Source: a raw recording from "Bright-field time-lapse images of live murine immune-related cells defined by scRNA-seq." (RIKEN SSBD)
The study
The depositors filmed single live mouse cells in bright field, then isolated each with an automated cell picker and assigned its type by single-cell RNA sequencing. One set covers three cell lines (T cell, leukemia, hematopoietic progenitor), apparently imaged as a mixture (inferred from the file name); another covers primary blood CD4+ T, CD8+ T and B cells.

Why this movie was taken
It is one of many recordings in a collection pairing live-cell images with sequencing-defined types, and was not chosen for a particular event. This cell was typed as the hematopoietic progenitor line. Single panel, greyscale transmitted light, one focal plane, Nikon Ti2-E, 20x objective; no fluorescent marker, and brightness is optical contrast that depends on focus. 30 frames, 1 min apart, 0 to 29 min. The field is 32 x 32 µm, enlarged 4x from 100 x 100 px (0.08 µm per pixel as shown), with fixed contrast and no frame averaging. The crop appears re-centred on the cell (inferred), so travel across the dish cannot be read. No treatment or control is recorded; medium, temperature and substrate are unknown.

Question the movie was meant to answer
What do the outline, size and internal texture of a live cell of this type look like in bright field, and do they change over 29 min?

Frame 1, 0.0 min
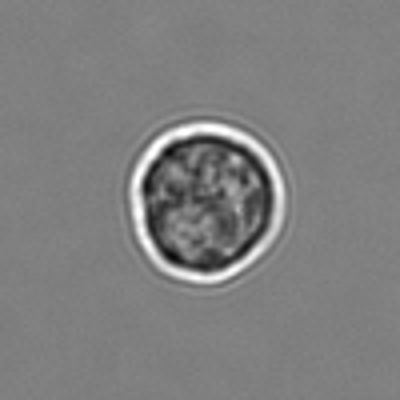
A hematopoietic progenitor is an immature blood-forming cell that grows and divides in suspension. In such cells generally, a thin actomyosin cortex under the plasma membrane pulls against internal pressure and rounds the cell. A large nucleus fills much of the interior, with mitochondria, vesicles and ribosome-rich cytoplasm packed around it. Local changes in cortical tension or membrane attachment can produce blebs, ruffles or a uropod within seconds to minutes, and motors and thermal agitation keep shuffling the organelles. The recording asks how much of this activity shows as changes in outline, size or texture over 29 min in a cell whose identity comes from its RNA.

At the start the cell is alone, rounded and unpolarised, roughly 11 to 12 µm across, with no protrusion or bleb. Its edge is smooth but slightly flattened along one lower flank, so cortical tension is probably not quite even around it, or the cell is settling from an earlier shape change. The continuous, sharp boundary suggests an intact membrane. The interior is densely mottled with granules about a micrometre or less in size, probably organelles and chromatin together; no nuclear border can be traced, and there is no cleavage furrow or clear metaphase plate. The bright rim is refraction at the cell edge, not a structure.

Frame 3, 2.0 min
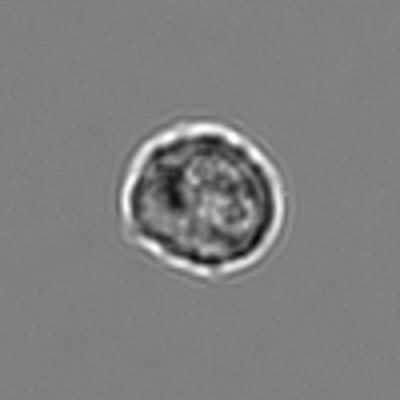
The progenitor is remodelling its cortex within minutes without becoming clearly polarised. At 1 min the smooth outline has become slightly oblong with a blunt shoulder, and by 2 min it is gently scalloped, with a long flattened flank ending in a corner where a faint nub just protrudes. Because overall size hardly changes, the cell is redistributing its contents rather than swelling or shrinking. Uneven actomyosin contraction, or small ruffles where actin pushes on the membrane, would act this fast; a cell rolling in the medium could also present a new profile.

The interior moves in two steps. In the first minute much of its texture turns clockwise together by roughly 40°, so either the whole cell turns or its contents turn beneath the cortex. In the second minute that pattern is lost: a dark bar about 3 µm long separates a smoother region beside the corner from a coarsely granular, rounded one opposite. It may be a nuclear fold or a cluster of organelles. It is off-centre and was absent a minute earlier, so it is weak evidence for a metaphase plate. The thinner rim suggests that focus or cell height also shifted, which could have brought the bar into view.

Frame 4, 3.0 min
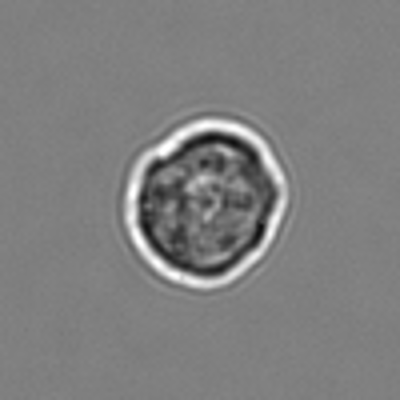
The progenitor's cortical deformations are short-lived and change place. Within a minute the flattened flank and its cornered nub have rounded out, while a shallow notch has formed on the upper left flank and a blunt corner on the opposite side. Shifting patches of actomyosin contraction could produce this: a patch draws the surface in, and neighbouring, less tense membrane bulges until the cortex there re-forms. No bleb separates from the body and no leading edge or uropod persists, so the cell still has no stable axis. Rolling could also move a dent to a new position, and one frame per minute cannot exclude it.

The dark bar has broken up into scattered granules, and the smooth and coarse halves are no longer distinct. A metaphase plate is now less likely, though it could be turned out of view; an organelle cluster or nuclear fold fits better. The thicker rim indicates another change in focus or cell height, so some of this reorganisation may be optical.

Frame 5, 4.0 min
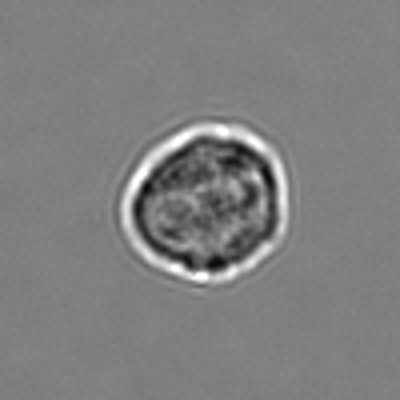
The progenitor keeps remodelling its cortex one patch at a time: the notch on the upper left flank has opened into a long, nearly straight edge and the opposite corner has rounded off, so both deformations lasted less than about two minutes. A new one has appeared at the lower pole, where a nub 1 to 2 µm wide barely protrudes between two small dark indentations. The membrane may be bulging through a locally weakened cortex while tenser cortex on either side holds it in, as in an early bleb. A small actin-driven ruffle or a membrane fold would look similar. The cell shortens pole to pole by about 0.7 µm and widens by about half as much or a little more, with its projected area unchanged, so it is redistributing its contents and shows no volume loss.

Inside, dark granules now gather toward the upper right, some in a curved cluster, while the left side is smoother. Organelles have probably shifted, but rolling or refocusing could also rearrange the texture; no metaphase plate or furrow is visible.

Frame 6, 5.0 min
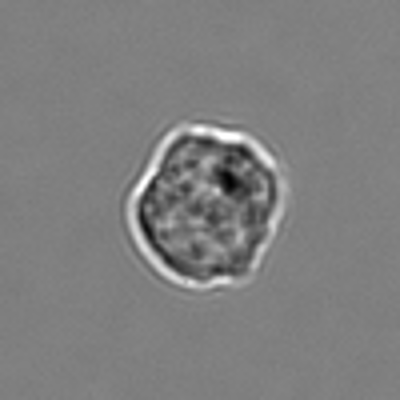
The progenitor's cortex is now deforming at several places at once, so "one patch at a time" was too simple. The nearly straight upper left flank has become shallowly concave, with further dips at the top, along the lower right flank and at the lower pole, and blunt corners between them. The nub no longer stands out, and no rounded bleb has grown from it, so it was probably a brief ruffle, a fold or a bulge that was quickly pulled back. Several contracting actomyosin patches, with slacker membrane between them, would give this angular outline. The cell is slightly narrower and longer, so it has mainly changed shape; the fainter right rim suggests that side has tilted or thinned.

Inside, a compact dark body 1.5 to 2 µm across now lies where dark granules had gathered at the upper right. They may have clustered, but a nucleolus, lipid droplet or vesicle brought into focus by rolling would look similar.

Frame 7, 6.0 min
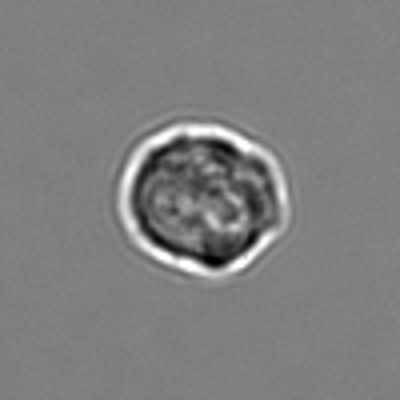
The progenitor has redistributed its shape within a minute, shortening pole to pole and widening slightly, so its long axis now lies roughly crosswise. The concave upper left flank has rounded out, as expected if a contracting cortical patch relaxed and internal pressure pushed the membrane back. On the right, a broad low lobe now lies between a shallow dip above and a sharp corner below, and the lower pole has drawn into a blunt point. The lobe could be membrane bulging between tenser cortical patches or a broad ruffle, but it has no narrow neck like a classic bleb. The cell may also simply have rolled; one new long axis is not yet polarity.

The compact dark body is gone, replaced by bright curved segments right of centre and a smoother, rounded area on the left that might be part of the nucleus. So rapid a loss favours a body that rolled or went out of focus over a lasting organelle cluster, and the thicker rim supports a focus or height change.

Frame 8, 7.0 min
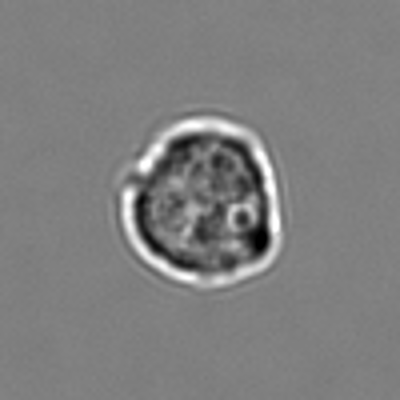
The progenitor has shifted its long axis again, lengthening pole to pole and narrowing, so the crosswise axis of a minute ago was not polarity. The broad lobe on the right is gone, and that flank now runs nearly straight to a blunt lower right corner, as if a cortical patch along it had tightened. The dark pointed region from the lower pole may have moved to this corner by rotation, but the other landmarks do not turn with it, so rolling alone is a poor explanation. On the upper left flank the bright rim is interrupted for about 1 µm by a faint grey bridge reaching outward, probably a small bleb, ruffle or fold; a break in refraction there does not show a membrane rupture.

Near the right flank a bright ring about 2 µm across with a dark centre suggests a vesicle, vacuole or lipid droplet. It may be the structure behind the earlier curved segments, now better focused, so it need not be newly formed.

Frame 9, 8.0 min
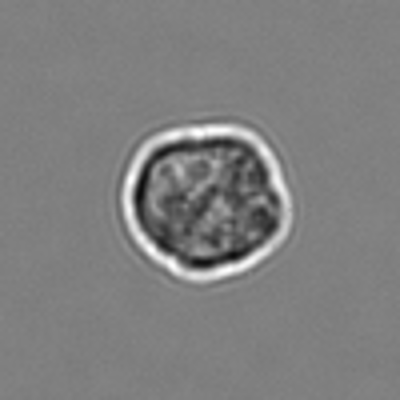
The progenitor has swung back to a crosswise long axis, shortening pole to pole by nearly 1 µm and widening by about as much, so it is again redistributing its contents with little sign of volume change. The right flank, nearly straight a minute ago, bulges once more as a blunt lobe below a shallow dip, much as it did at 6 min. A slacker stretch of cortex there may repeatedly yield to pressure and be pulled back, but three frames cannot establish an oscillation, and rolling could return the same profile. A small new notch indents the lower left flank.

The grey bridge on the upper left has gone and the rim is continuous, which fits a brief bleb, ruffle or fold and gives no sign of lasting membrane damage. The bright ring has given way to broken arcs around a dark patch inside the lobe. These may be the same vesicle or droplet, carried outward or tilted out of focus, but the rest of the interior no longer matches the pattern of a minute earlier at any in-plane turn, so the link is a guess.

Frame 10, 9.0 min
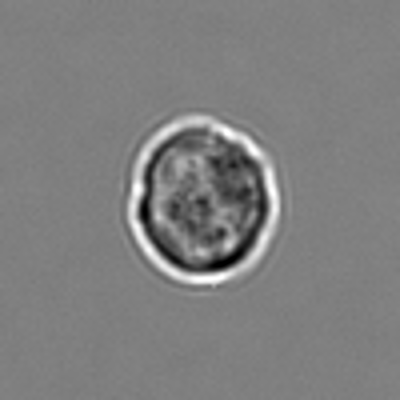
The progenitor has swapped its long axis for a fourth consecutive minute, lengthening pole to pole by about 1 µm and narrowing by slightly more, which is mainly redistribution of its contents. Alternating tension in different cortical regions could drive this, but sampling once a minute cannot reveal the true rhythm. The right-hand lobe is gone, that flank and the lower pole are evenly rounded, and deformation now centres on a flattened, scalloped upper right flank and a small left-flank notch. The landmarks do not turn together, so simple in-plane rotation is unlikely, though tumbling remains possible.

Beside the scalloped flank, the upper pole holds a shallow, smooth grey cap with few granules. Membrane may be bulging there ahead of the organelles, as in a broad early bleb, but a ruffle or tilted fold would look similar. Dark granules lie beneath the scalloped flank, where contraction may have crowded them. The ringed vesicle or droplet can no longer be identified, so its fate is unknown.

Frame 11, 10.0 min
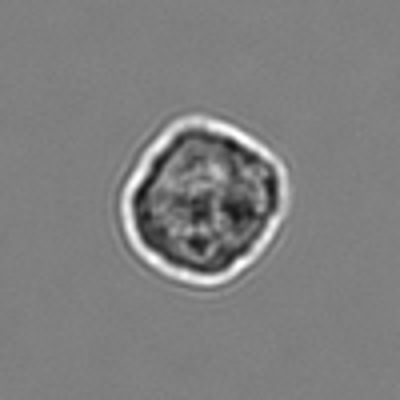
The progenitor has become angular rather than simply swapping its long axis again. It widens by more than 1 µm while its pole-to-pole length hardly changes, ending about as wide as long, so the minute-by-minute alternation has broken and never amounted to a demonstrated rhythm. The upper left, upper right and lower right flanks have flattened between blunt corners, as if several cortical patches tightened together while slacker stretches bulged. Projected area rises by about 5 to 7%, so the cell has probably flattened or tilted slightly; bright field does not report its volume.

On the right, a broad lobe has reappeared above a shallow dip. Granules already fill it, so cytoplasm and organelles have moved out with the membrane, unlike a fresh, organelle-poor bleb. The scalloping on the upper right, the left notch and the grey cap at the upper pole have gone, so the cap did not grow into a lasting bleb.

Much of the interior texture turns clockwise together by about 25°, so the whole cell or its contents rotated while the outline was being reshaped. Dark material sits behind the lobe, and a dark body with a bright border lies near the lower pole. It could be a vesicle or droplet; a small dark spot beside a bright crescent nearby a minute earlier may be the same body, but its identity with the ringed one at 7 min is uncertain.

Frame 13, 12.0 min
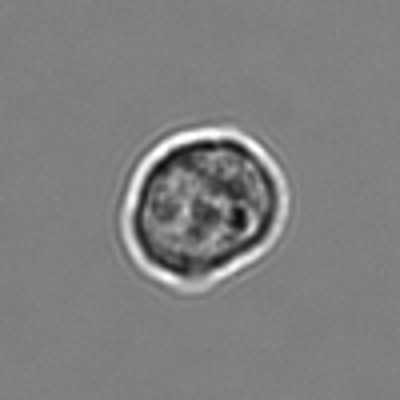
The progenitor has relaxed much of its angular outline, while local bulging continues at a new site. By 11 min the left side rounds out, as it would if several tense cortical patches slackened, leaving a blunt corner at the upper right. By 12 min that corner is smoothed away and the lower pole projects as a nub about 2 µm wide beside a flattened lower right flank. The nub is grey and granule-poor, and the dark inner border is interrupted at its base. Membrane may be pushing out through weakened cortex as an early bleb, though a ruffle or tilted fold remains possible. Overall size stays nearly constant.

The interior turns back counterclockwise by about 20° to 11 min, and the body near the lower pole goes with it and clears into a ring about 2 µm across. Moving with its surroundings strengthens the case for a discrete vesicle or droplet inside the cell. At 12 min a dark body with a bright crescent lies near the lower right flank. The texture as a whole seems to turn further the same way, by less than the 60° needed to carry the ringed body there, so it may have moved past its neighbours or tumbled, or this may be the dark body seen on the right at 11 min.

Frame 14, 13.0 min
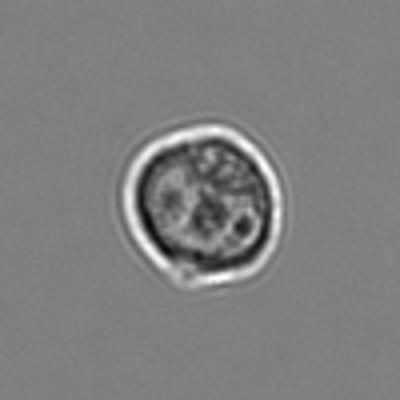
The progenitor's small protrusion at the lower pole has survived for at least a minute, unlike most earlier nubs, with no sign of growth into a large bleb or uropod. It still interrupts the bright rim and now contains a small grey spot, while dark material lines more of its base. Cytoplasm may have entered an early bleb as cortex re-forms, but a folded ruffle or an attached vesicle would look similar.

The interior stays recognisable from one minute to the next. The dark patch on the left, the body near the lower right flank and the nub all edge clockwise, by about 10 to 20°, but the granular texture as a whole matches best with almost no turn. The outer landmarks have therefore shifted a little without clear rotation of the whole cell, and the rounder lower right side and slight narrowing are probably real deformation.

The lower right body again shows a nearly complete ring around a dark centre, favouring a persistent vesicle or droplet. The smooth left area with its dark spot could be nucleus and nucleolus, but no full nuclear border is visible.

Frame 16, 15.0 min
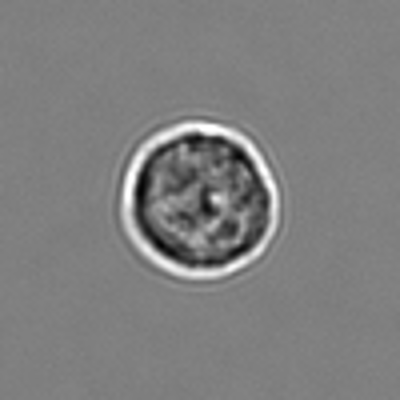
The progenitor has pulled its outline close to round, and the small lower-pole protrusion did not last. By 14 min the nub is gone and the rim there is continuous, as expected if re-formed cortex drew an early bleb back in, or if a ruffle collapsed; in other cells blebs retract over 1 to 2 min [PMC4632591]. An out-of-plane roll could also have hidden it. Tension is still uneven: the upper right flank stays flattened, and at 15 min it runs into a low, blunt shoulder on the right. Overall size has barely changed.

Inside, the contents turn clockwise together by about 25 to 30° to 14 min. The ringed body moves about 1.5 µm along an arc at nearly constant distance from the centre, and the rest of the texture turns by a similar angle. By 15 min they swing back by about 10°, while the ring and its dark centre fade. Because the flattened flank stays in place, the contents may be turning beneath the cortex, though a flank newly formed there would look the same. The body has now persisted for several minutes, which strengthens the case for a discrete vesicle or droplet.

The smooth left area and its dark spot are faintly recognisable at 14 min, where this turn would carry them, but not at 15 min, so their reading as nucleus and nucleolus stays open. A bright spot beside a dark one near the centre stands out at 15 min, probably a refractile granule entering focus.

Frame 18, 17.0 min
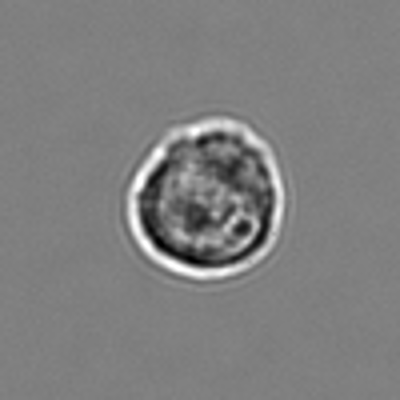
The progenitor reshapes the upper half of its cortex while the opposite side stays comparatively stable. By 16 min the near-round outline has become angular, and a lobe 2 to 3 µm wide bulges at the upper right beside a sharp cleft. Dark material already lies inside it, so cytoplasm has probably followed the membrane out. By 17 min the lobe is gone and activity centres on the upper pole and upper left flank, which carry low bulges separated by shallow dips. The upper left bulge is grey and lacks the dark inner border, as in an early bleb, though a ruffle or fold could look similar.

The ringed body and the dark patch beside it remain recognisable and shift only modestly, so whole-cell rolling poorly explains these changes; local contraction and yielding of actomyosin cortex fits better. Overall size shows no lasting change.

The ringed body edges outward by under 1 µm, and its dark centre sharpens again. Its earlier fading was therefore probably optical, not dissolution. The central bright spot has vanished, as expected of a granule leaving focus.

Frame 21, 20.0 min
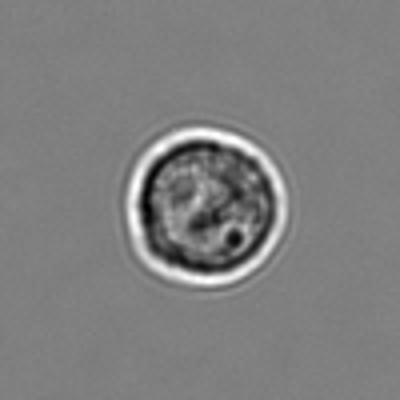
The progenitor withdraws the bulges on its upper half and rounds up, as expected if cortex re-forms under them and actomyosin tension evens out. By 18 min the outline is faceted, with only a blunt corner at the upper pole, and by 19 to 20 min it is nearly round apart from small dips. No bleb has persisted and overall size is about the same. The thicker, more continuous rim could mean a taller cell or a change in focus.

The interior swings while the surface quietens. The ringed body turns about 30° one way by 18 min, stays there, then swings back by 20 min; from 19 to 20 min the central dark patches and a grey patch on the left turn the same way by a similar angle. Cell rocking, or the contents rotating beneath the cortex, could do this; a round outline cannot separate them.

The body blurs into a wider, paler ring at 18 min and is compact and dark again at 19 min, so it probably left focus briefly. Its survival favours a lasting vesicle or droplet.

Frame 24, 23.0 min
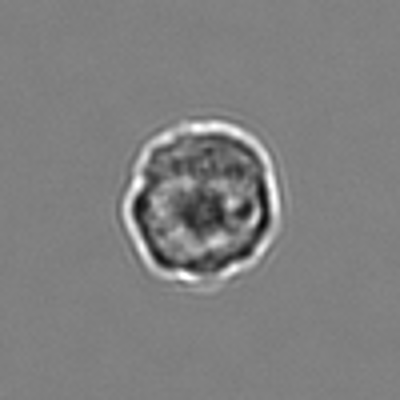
The progenitor leaves its rounded phase and deforms again, so evening out cortical tension was only a pause. At 21 min a blunt corner rises on the right beside a flattened upper flank. By 22 min it has rounded off, while the lower pole is drawn to a blunt point between straightened flanks. At 23 min that point has shortened to a faint nub where the rim is broken, and a broad cap several micrometres deep occupies the upper pole, set off by a notch on the left. The cap's weak dark border and fine granules suggest cytoplasm pushed beneath yielding cortex, though tilt or a focus change, supported by the thinner rim, could contribute. With only a slight dip opposite, the notch is poor evidence for a cleavage furrow.

The ringed body travels some 35–40° up the right side, mostly after 21 min, at nearly constant distance from the centre; cell rotation or contents turning beneath the cortex would fit. A dark central patch about 3 µm wide emerges at 23 min, irregular rather than plate-like, probably clustered organelles or nuclear material.

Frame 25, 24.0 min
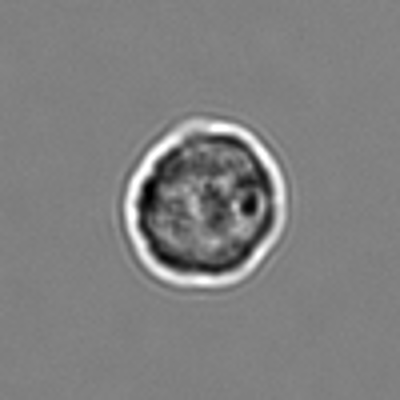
The progenitor evens out its cortex again, pulling in the lower-pole nub and filling out the left notch within a minute. Its projected area rises by about 6%, within the range it has already shown, so this is no evidence of growth. The rim at the lower pole is continuous and the broad upper cap is no longer set apart, as expected if cortex re-formed beneath yielding membrane and tension redistributed. A furrow would normally deepen, so loss of the notch further weakens any case for division. Tension is still uneven: the upper left flank is straight and a blunt corner remains at the lower right. A low grey bump just left of the upper pole, where the dark inner border fades, may be a new early bleb or a ruffle.

The ringed body is now sharper and darker but has moved only about half a micrometre, so its recent turning has slowed. The central dark patch has broken into scattered granules, favouring an organelle cluster or a passing focal view over condensed chromosomes; the thicker rim suggests that focus or cell height changed too.

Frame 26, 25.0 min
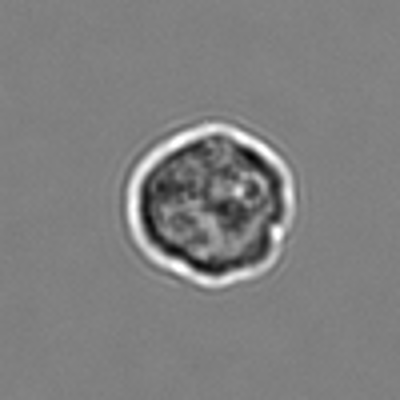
The progenitor's cortex becomes uneven again: within a minute the fairly even outline turns angular, with a sharp, narrow cleft in the lower right flank and a low lobe below it. A strongly contracting actomyosin patch could pull membrane inward while slacker cortex beside it bulges, though a fold between two ruffles would look similar. The bright spot in the cleft may simply be light focused by the indentation. A shallower dip on the lower left does not lie opposite it, so this pattern does not suggest a cleavage furrow. The cell is only about half a micrometre wider and shorter, so it has mainly changed shape.

The low bump near the upper pole gives way to a blunt, granule-filled corner, with no isolated bleb.

The ringed body moves up by over 1 µm, so its turning has picked up again; the surface corners do not follow consistently, favouring some internal movement over rigid rotation alone. Its dark centre is paler inside a fuller ring, probably from a focus or tilt change. Dark material gathers again below it, as organelles may be regrouping.

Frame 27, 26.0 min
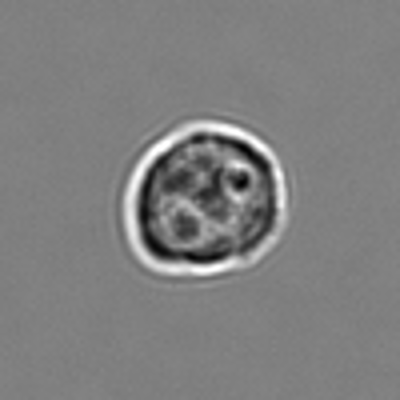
The progenitor releases the sharp cleft within a minute, so this was a brief local deformation, with no sign of a division furrow. The lower right flank now runs as a straight, blunt facet, and the left dip has filled out. Contracting actomyosin there probably relaxed and let pressure push the membrane back, although a fold opening between ruffles would look the same. The rim along the facet is weak, with faint streaks beneath it and a tiny dent at its lower end, so membrane may still be folded or tilted there. The cell is about 0.7 µm shorter pole to pole and no wider; a height change could account for this without volume loss.

The ringed body shifts inward by roughly half a micrometre and turns little, while its centre becomes darkest within a full ring; its paling was therefore probably optical. The dark material resolves into separate patches divided by pale bands, including one about 2 µm wide at the lower left. These patches do not turn together, which suggests internal rearrangement or a new focal view. Their identity as organelle clusters or nuclear material remains open.

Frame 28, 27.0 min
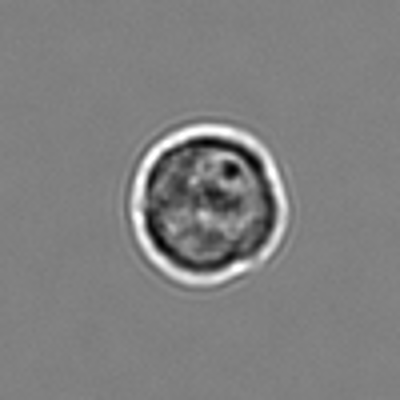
The progenitor evens out most of its cortex again while its contents turn as a block. It lengthens pole to pole by about half a micrometre and narrows by as much, so it mainly changes shape. The straight upper left flank rounds out, as expected if actomyosin tension relaxed there. The lower right flank stays uneven: its small dent has deepened into a shallow notch with a broken rim, beside a straighter right flank. A persistent fold or tense cortical patch would explain this; nothing opposite it suggests a furrow.

The ringed body turns about 30° toward the upper pole at nearly constant distance from the centre. The lower left dark patch, now fainter, and the rest of the texture turn with it by much the same angle, so this is not transport of one organelle. The notch lies within 10° of the earlier dent, which hints that the contents turned beneath the cortex. The outline as a whole does not settle it, however, because a cell that turned rigidly and then made a new dent would look similar. The body's centre stays compact and very dark while its ring opens into arcs, probably from tilt or focus, supporting a lasting vesicle or droplet.

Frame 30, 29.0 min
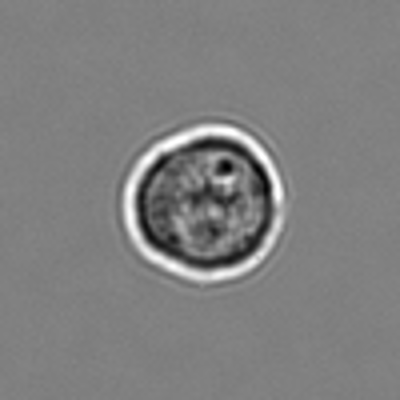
The progenitor ends the recording still remodelling its cortex, with no stable axis. By 28 min the lower right notch has largely filled in, so it was a passing fold or contraction; the right flank has straightened and the lower pole is bluntly pointed. By 29 min the right side rounds out, while flattened upper and lower left flanks leave a broad left lobe between them. The cell shortens pole to pole by about 0.6 µm in that last minute, with little width change, so some height change or tilt is likely. Shifting actomyosin tension still fits best.

The ringed body and the texture around it swing back together by about 10°, then forward again by about 15°, so the contents rock with little net turn. The body's dark centre persists while the ring widens, then becomes a crescent, probably through tilt or focus. A vesicle or droplet remains likely, but bright field cannot identify it. Over 29 min, outline and texture change repeatedly, projected area stays within about 7% of its mean with no sustained trend, and no division is seen.

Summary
The progenitor behaves like a pressurised cell under a restless cortex. Probably, patches of actomyosin tighten and flatten or indent the surface, slacker stretches bulge, and re-forming cortex draws them back. No molecule was labelled, so this mechanism is inferred. The cell starts nearly round, 11 to 12 µm across, deforms from 1 min, and changes its long axis repeatedly from 5 to 9 min. It turns angular at 10 min and relaxes by 12 min, when a nub appears at the lower pole; the nub lasts to 13 min and is gone by 14. Upper bulges at 16 to 17 min give way to a nearly round outline at 19 to 20 min. Deformation resumes at 21 min, with a broad upper cap at 23 and a sharp cleft at 25, each largely gone a minute later. Inside, the texture turns as a block in several intervals, back and forth by about 10 to 40° a minute. One ringed body, followable from about 12 min, swings with it and ends nearer the upper pole, mostly through turning after 21 min. No stable front, uropod or division appears.

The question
The movie answers this partly. The outline is clear: a rounded, unpolarised cell whose surface changes within a minute between nearly round (0, 14 and 20 min), lobed or angular (6, 10 and 25 min), and nubbed or notched (12 and 23 min). Projected size stays near 11 to 12 µm; its area varies by a few per cent with no sustained trend, but cell height, and so volume, was not measured. The interior is densely granular. From 1 to 8 min its pattern is mostly unrecognisable from one minute to the next, as tumbling or refocusing would also cause; later it often survives and turns. No full nuclear border can be traced. One cell cannot show what is typical: of two other progenitors in the collection, one stays similarly rounded and faceted, while the other elongates to about twice its width and forms large lobes.

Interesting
1. A ringed body about 2 µm across persists for at least 17 min, from 12 to 29 min, and a similar ring at 10 to 11 min may be the same. It could be a vacuole, lysosome or lipid droplet. I am fairly confident it is one structure, but not of its identity. Lipid dye, LysoTracker and a fluid-phase dextran, with z-stacks, would separate these.

2. The contents turn as a block: clockwise by about 30° from 13 to 14 min and 40° from 19 to 20, counterclockwise by nearly 30° from 21 to 22 and from 26 to 27. I am confident of the turning, because the texture apart from the ringed body shows it too. Whether the whole cell rocks, or its contents turn beneath the cortex through cortical flow or nuclear rotation, is open: a notch barely shifts from 26 to 27 min, but the outline changes too much to serve as a reference. Surface beads and a nuclear dye, imaged in 3D every few seconds, would test it, followed by actin or microtubule inhibitors.

3. Deformation seems to pause at 19 to 20 min and then resume, with granule-poor nubs (12 min) and granule-filled lobes (10 min) both retracting within a minute or two. That is about how long bleb retraction takes in other cells [PMC4632591], but ruffles could be as brief. Tension may fluctuate below the threshold for stable polarity. I am confident of the shape changes, but not of blebbing or a rhythm. Actin and membrane reporters at second intervals, with blebbistatin or a ROCK inhibitor, would distinguish blebs from ruffles and tumbling.

